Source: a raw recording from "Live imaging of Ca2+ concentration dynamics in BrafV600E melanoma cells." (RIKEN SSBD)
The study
The authors ask what triggers Ca2+ transients in mouse tumour cells, used as a proxy for prostaglandin E2 secretion. They image tumours in living mice and cultured melanoma cells, either parental or lacking the thromboxane A2 receptor gene Tbxa2r.

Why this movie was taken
It is the baseline for one dish of parental BrafV600E mouse melanoma cells, serum-starved, with nothing added. It is one of a set of 3-minute recordings from six dishes, taken in sequence as medium and then thromboxane receptor agonists were added. Left: GCaMP6s in grey, brighter when cytosolic Ca2+ rises (fixed contrast, gamma 0.7). Right: dF/F of the same field, black (0) through red and yellow to white (1 or more). F is each pixel's 20th percentile over the movie, background included; field-wide brightness changes were subtracted. Movement and focus shifts also appear in dF/F, and a rise lasting the whole movie does not. Wide-field, 40x; 19 frames about 10 s apart (4 s exposure), 0 to 181 s, so brief events can be missed or blurred. 0.568 µm per pixel, each panel about 310 µm wide; binned 5 x 5 and lightly smoothed. No scale bar or clock is printed.

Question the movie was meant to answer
What does calcium do in parental cells before any addition?

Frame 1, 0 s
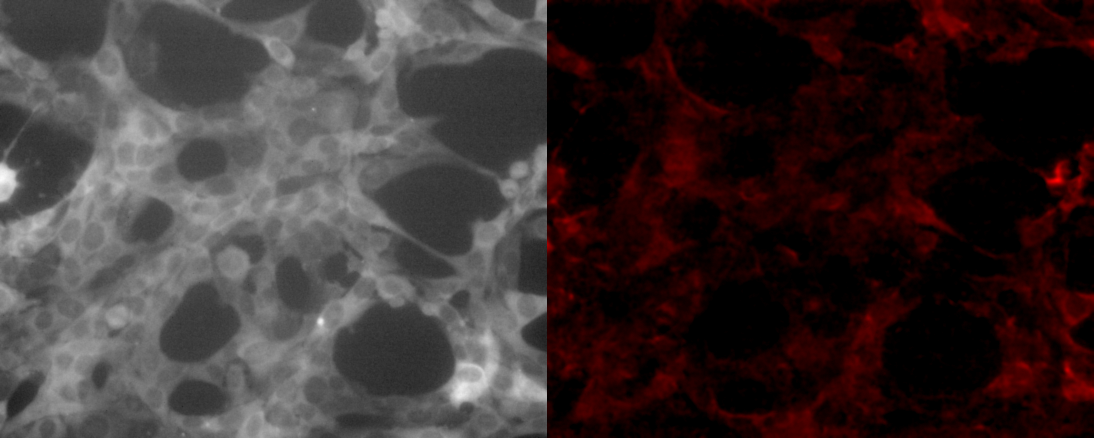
These parental BrafV600E melanoma cells are resting, with no cell in an obvious large Ca2+ transient. They form a crowded, net-like sheet around cell-free gaps, with thin strands of cells bridging between gaps. GCaMP6s fills the cytoplasm and is weaker over many nuclei, so these appear as dimmer ovals.

In other cells, pumps keep cytosolic Ca2+ near 100 nM. The thromboxane A2 receptor typically couples through Gq to phospholipase C; the resulting IP3 opens ER channels, and Ca2+ rises for seconds to minutes. Ca2+ can also activate cytosolic phospholipase A2, which frees arachidonic acid for prostaglandin E2 synthesis, hence the use of Ca2+ as a proxy for secretion. Serum starvation removes most outside agonists, so this baseline asks whether the cells fire by themselves or through signals they release to one another.

At this moment dF/F is low and diffuse across the sheet, more like a slight offset from each pixel's baseline than separate cells firing. It is highest in small patches among rounded cells at the sheet's edge, where a local Ca2+ rise or cell movement could explain it. A few rounded cells are bright in GCaMP6s but mostly weak in dF/F; they may hold steadily high Ca2+, more sensor or simply greater thickness.

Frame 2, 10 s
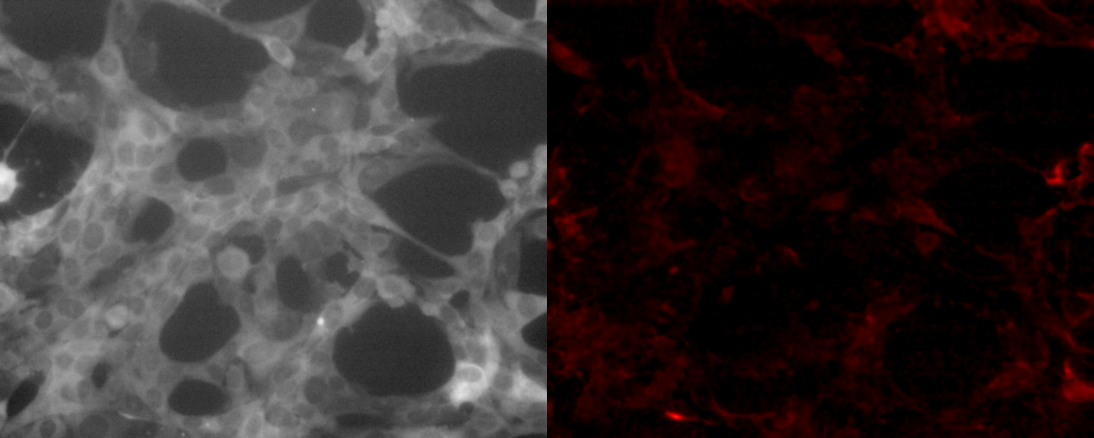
One thin, elongated cell or cell process near the lower edge of the sheet, left of centre, has probably begun a local Ca2+ rise. A narrow streak there is now clearly brighter in both GCaMP6s and dF/F, and it was not there 10 s ago. With nothing added, a rise like this could come from spontaneous IP3-driven ER release, Ca2+ entry, or a signal released by a neighbour. A thin process shifting into focus could look similar, so the next frames must show whether it decays or spreads. Its neighbours have not followed with comparable rises. Further up, one end of a thin cell lying along the edge of the lower-left gap also brightens, much more weakly; this could be a small local Ca2+ release confined to that end.

Elsewhere the faint dF/F has mostly dimmed together across the sheet, by about a third. The cell-free gaps dim in step, so bleaching, illumination or focus explains this better than Ca2+ settling. The patches among rounded cells at the sheet's edge keep their shape but weaken too, some as much as the sheet, so part of their signal is probably that shared offset.

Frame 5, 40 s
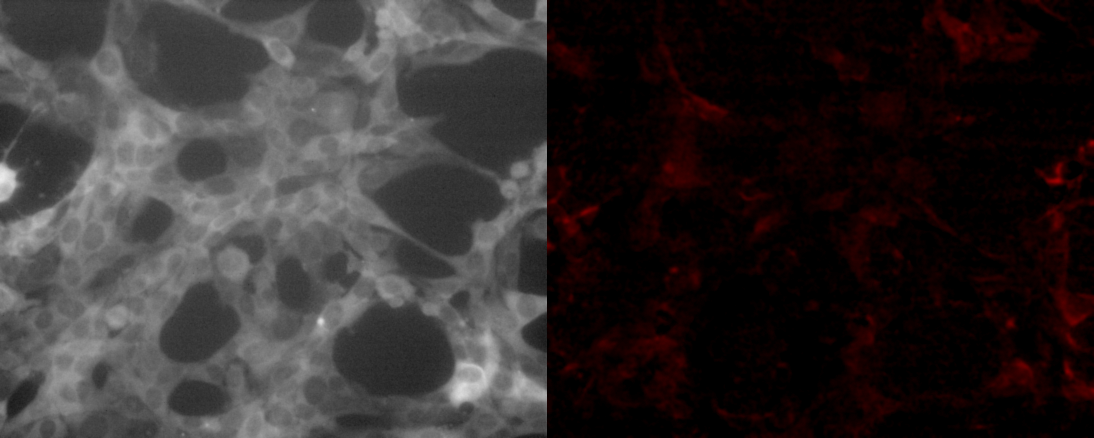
The thin cell or process near the lower edge is almost back at rest. Its signal appeared within one 10 s step, kept about three quarters of that height at 20 s and nearly half at 30 s, and was almost gone by 40 s. Fast onset and slower decay at a fixed position favour a real Ca2+ transient over a focus shift. Pumps returning Ca2+ to the ER and out of the cell probably ended it. No comparably strong rise appeared in the adjoining cells, so there's no sign here of a spreading wave, whether through gap junctions or a released signal.

The thin cell along the lower-left gap also gave a small transient. Its upper end was strongest at 20 s, faint at 30 s and quiet by 40 s, while its lower end hardly changed, so this release stayed local and didn't carry the whole cell.

Other single cells change only faintly. One beside a gap at the right is outlined at 20 s and fades by 40 s, while another at the right margin strengthens slightly from 20 to 40 s. These may be small, unsynchronised Ca2+ fluctuations. Most patches among rounded cells remain visible but have lost roughly half their initial signal.

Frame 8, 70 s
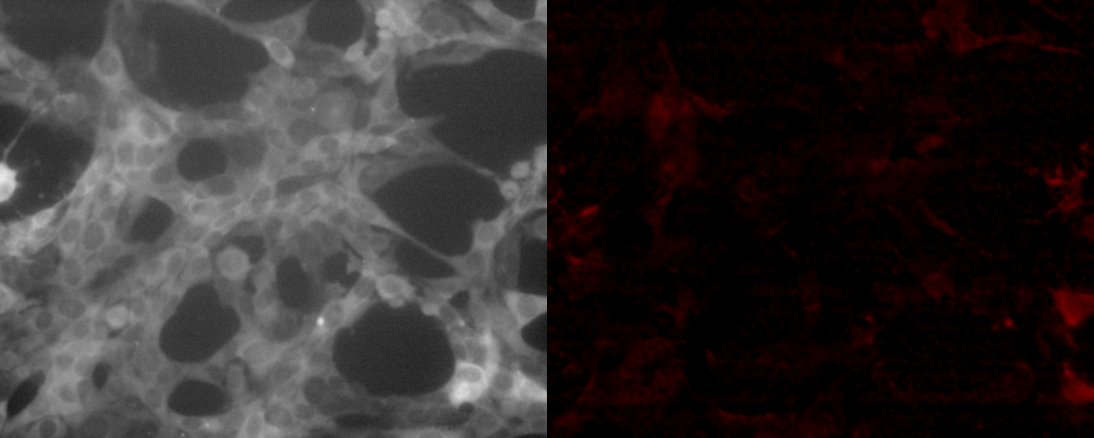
One cell at the right margin has gone into a sustained Ca2+ rise, confirming the slight increase noted there at 40 s. Its wedge-shaped body is clearly stronger in both GCaMP6s and dF/F by 50 s and holds near that level through 70 s. The signal fills the visible body rather than tracing its edge, which favours Ca2+ over movement. The earlier process had nearly recovered within 30 s, so this cell is probably balancing clearance with continuing ER release or Ca2+ entry, perhaps store-operated; the movie can't tell these apart.

A second cell across a small gap, which had dimmed since the start, brightens again gradually and weakly by 70 s. A small bright body beside the large lower gap, roughly 35 µm from the wedge-shaped cell, peaks with it at 50 s and then declines faster. The three could share a released signal or be independent, and the field edge hides any neighbours beyond. Cells further into the sheet show only faint fluctuations, so no wave has spread inward.

The patches among rounded cells at the upper right and beside the large lower gap are now well below their starting level; slow movement, bleaching or falling Ca2+ could explain this.

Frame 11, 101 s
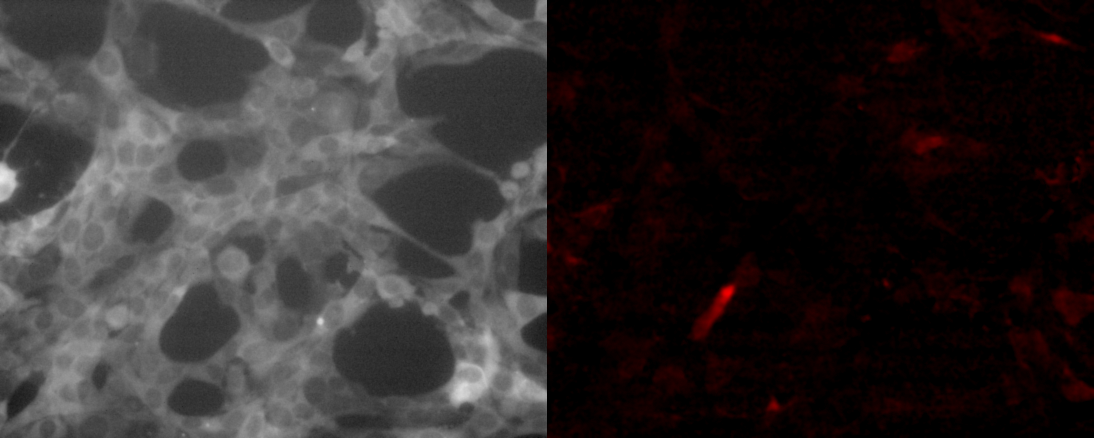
A second elongated cell deep in the sheet has started a strong Ca2+ rise while the cells at the right margin recover. This is the thin cell along the edge of the lower-left gap that gave a small transient at 10 to 30 s. It is barely raised at 80 s, clearly active by 90 s and still high at 101 s. Its upper end, where the small transient occurred, is again the strongest, about twice its lower end, so ER release or Ca2+ entry is probably concentrated there, though thickness could add to this. Only faint patches beyond its ends accompany it.

Near the lower edge, the process that fired at 10 s fires again at 90 s at about a third of its former height and is nearly gone by 101 s. A separate compact body beneath the lowest gap appears at 80 s and is strong by 90 to 101 s. The wedge-shaped cell falls to about half by 80 s and recovers slowly; its partner holds until 80 s and is dim by 101 s. Their rises therefore lasted tens of seconds before clearance won.

A cell group between the two large right-hand gaps peaks near 90 s, and a strand at the upper right margin brightens at 80 s. These scattered, staggered rises look like independent spontaneous activity, not a wave, though local released signals remain possible.

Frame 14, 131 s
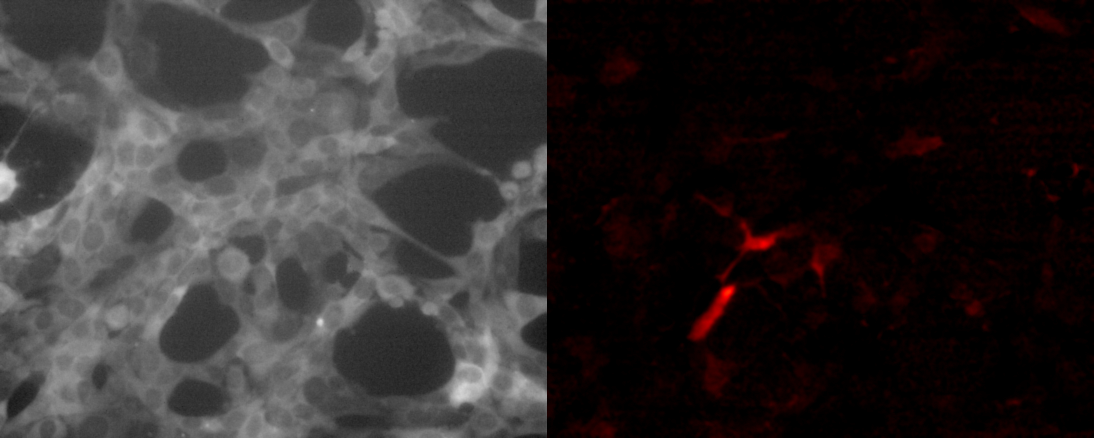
A local cluster of cells is now active, which weakens my reading of purely independent firing. Just beyond the upper end of the elongated cell at the lower-left gap, a branched cell that was quiet at 111 s is strongly active by 121 s. In that same step the elongated cell's upper end jumps by about 40%, and its lower end, which had lagged, has risen by about 70% by 131 s. Release or entry is therefore outrunning clearance there, and Ca2+ is filling the cell from its upper end downward. By 131 s the branched cell's rise extends further along its thin arms, including one reaching down toward the elongated cell. Ca2+ probably spread from the body outward, though the arms may simply have become detectable later.

A third cell nearby, with a tapering process, begins in the same step as the branched cell, at half strength, and is clear by 131 s. Such near-simultaneous starts suggest a shared local signal, by gap junctions or released ATP or prostanoid, but 10 s sampling can't give the order between these two. The roughly 30 s delay after the elongated cell's strong rise and the quiet cells around them leave coincidence possible.

The compact body at the lower edge decays by 131 s. The group between the right-hand gaps faded by 111 s and partly returned, so it fluctuates.

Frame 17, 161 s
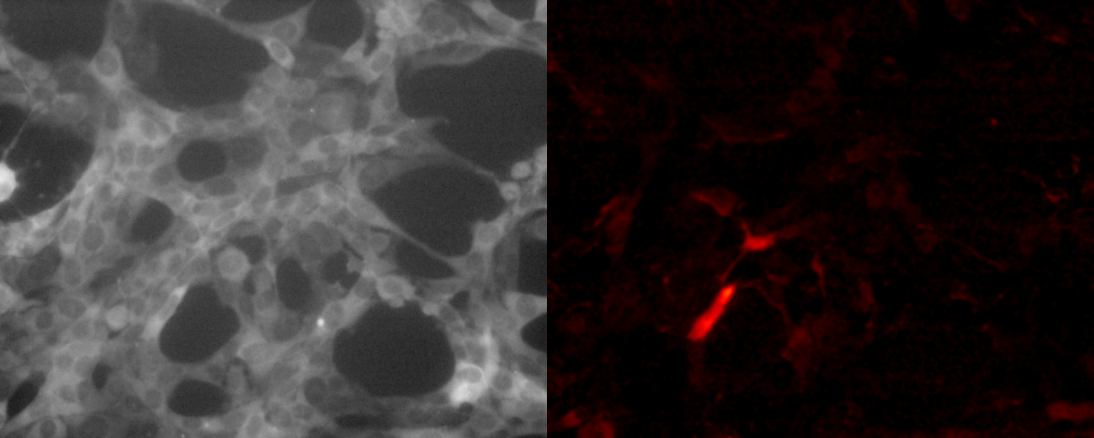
The active cluster is gaining cells while its first member is still loading with Ca2+. The elongated cell at the lower-left gap has been raised for about 70 s, and its lower end has now caught up with its upper end, so release or entry still exceeds clearance there. The branched cell stays high for at least 40 s. A cell at the near edge of the large lower gap is faint at 141 s, strong at 151 s and down to about a quarter by 161 s, a brief transient. The cell with the tapering process holds until 151 s and has lost only about a third by 161 s.

A body at the far end of the branched cell's upper arm fills in, and a thin strand from the elongated cell leads to a faintly rising cell by 161 s. Such contacts could carry IP3 or Ca2+ if gap junctions join them. The onsets lie further from the elongated cell the later they come, at roughly 1 µm/s. That is slower than astrocyte waves at 9 to 23 µm/s [PMC5640625] but within the 1 to 3 µm/s of gap-junction waves in the cochlea [PMC12153901], so speed doesn't exclude a relay. Many cells between stay quiet, so coincidence remains possible.

Away from the cluster, two adjoining cells at the lower-left corner of the field rise from 131 to 151 s, one of them with a clear cytoplasmic ring around a dim nucleus. By 161 s a cell at the lower right margin has risen as well. Activity is therefore not confined to one focus.

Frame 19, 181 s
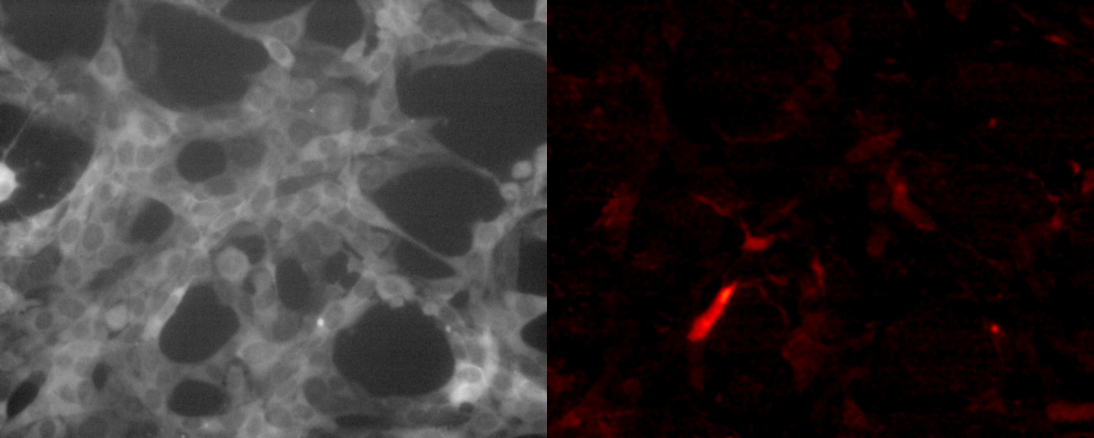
The cluster has stopped expanding: the branched cell is recovering while the elongated cell at the lower-left gap remains high, now for about 90 s. The elongated cell dips by about a quarter at 171 s and is back by 181 s, which fits repeated release or fluctuating entry better than one fixed plateau. The branched cell's body weakens and the arm reaching toward the elongated cell fades almost completely by 181 s, so clearance is gaining there. These different courses argue against tight coupling between the two and suggest each cell sets its own duration. The cell with the tapering process stays partly raised. The faintly rising cell at the end of the thin strand never builds a strong transient, which weakens my picture of progressive recruitment.

Elsewhere, an elongated cell at the inner end of the middle right-hand gap rises gradually from 161 to 181 s, with a weaker patch above it, and quiet cells separate it from the cluster. The lower-right marginal cell stays raised. At the lower-left corner, the ringed cell declines while its neighbour holds. A small body beside the large lower gap flares by 181 s. These probably fired independently of the cluster.

Over three minutes without agonist, these parental cells therefore show sparse, mostly unsynchronised Ca2+ rises lasting tens of seconds or more, with one possible local relay and no sheet-wide wave. The movie can't show whether thromboxane or prostaglandins drive them.

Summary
These serum-starved parental melanoma cells mostly hold cytosolic Ca2+ steady while a few release or admit it on their own schedules. In other cells, ER release through IP3 receptors and entry across the plasma membrane raise Ca2+, and pumps clear it; this movie shows only the resulting balance. A shared faint elevation at 0 s had largely faded by 40 s; the cell-free gaps dimmed with it, so bleaching, illumination or focus is likelier than Ca2+. One thin cell or process fired at 10 s, was almost at rest by 40 s and fired again weakly at 90 s. A wedge-shaped cell at the right margin was high from 50 to 70 s and less than half as strong by 101 s. An elongated cell beside the lower-left gap gave a small transient at its upper end at 10 to 30 s. It then fired strongly by 90 s, filled toward its lower end by 161 s and was still high at 181 s. A branched cell just beyond it and a tapering cell nearby both began at 121 s; the branched cell was recovering by 181 s. Separate cells rose at the lower-left corner (131 to 151 s), the lower right margin (151 to 161 s) and the middle right-hand gap (161 to 181 s). Most of the sheet never fired visibly.

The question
Before any addition, parental cells show sparse, mostly unsynchronised Ca2+ rises lasting from about 20 s to at least 90 s, without a sheet-wide wave. The movie answers this partly. The clearest evidence is the elongated cell at 101, 131 and 181 s and the branched cell at 131 s; the quiet sheet around them shows how rare such rises are. Baselines from two other parental dishes also show only a few active cells. The 10 s sampling and a baseline taken from the movie itself could hide brief or constantly raised Ca2+, and movement may explain some weak signals. Nothing here tests whether Tbxa2r, thromboxane or prostaglandin E2 is involved.

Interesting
1. The clearest responders here are thin, elongated or branched cells. They could be a more excitable state, or thin processes may simply show Ca2+ better against the sheet. Low confidence: wedge-shaped and rounded cells fire too, and the strongest responder in another parental baseline is a compact cell. Test: segment cells in all dishes, compare firing rate with shape, and add a Ca2+-insensitive fluorescent protein to correct for thickness and movement.

2. The elongated cell fires first weakly and locally, then strongly from the same end, climbs for over a minute and dips once at 171 s, while the branched cell beside it recovers. Its upper end may be a release or entry site, with repeated release or continuing entry sustaining the rise. Fairly confident of the time course, not of its cause. Test: remove external Ca2+ or block Orai channels during the rise, with faster imaging.

3. The branched and tapering cells start together about 30 s after the elongated cell's strong rise, in the same step as its second jump, and an arm of the branched cell reaches toward it. This could be a local relay or shared signal through gap junctions or released ATP or prostanoid, or coincidence. Low confidence. Test: compare neighbour delays with shuffled onsets, then use gap-junction blockers, apyrase, cyclooxygenase inhibitors and Tbxa2r-lacking cells.

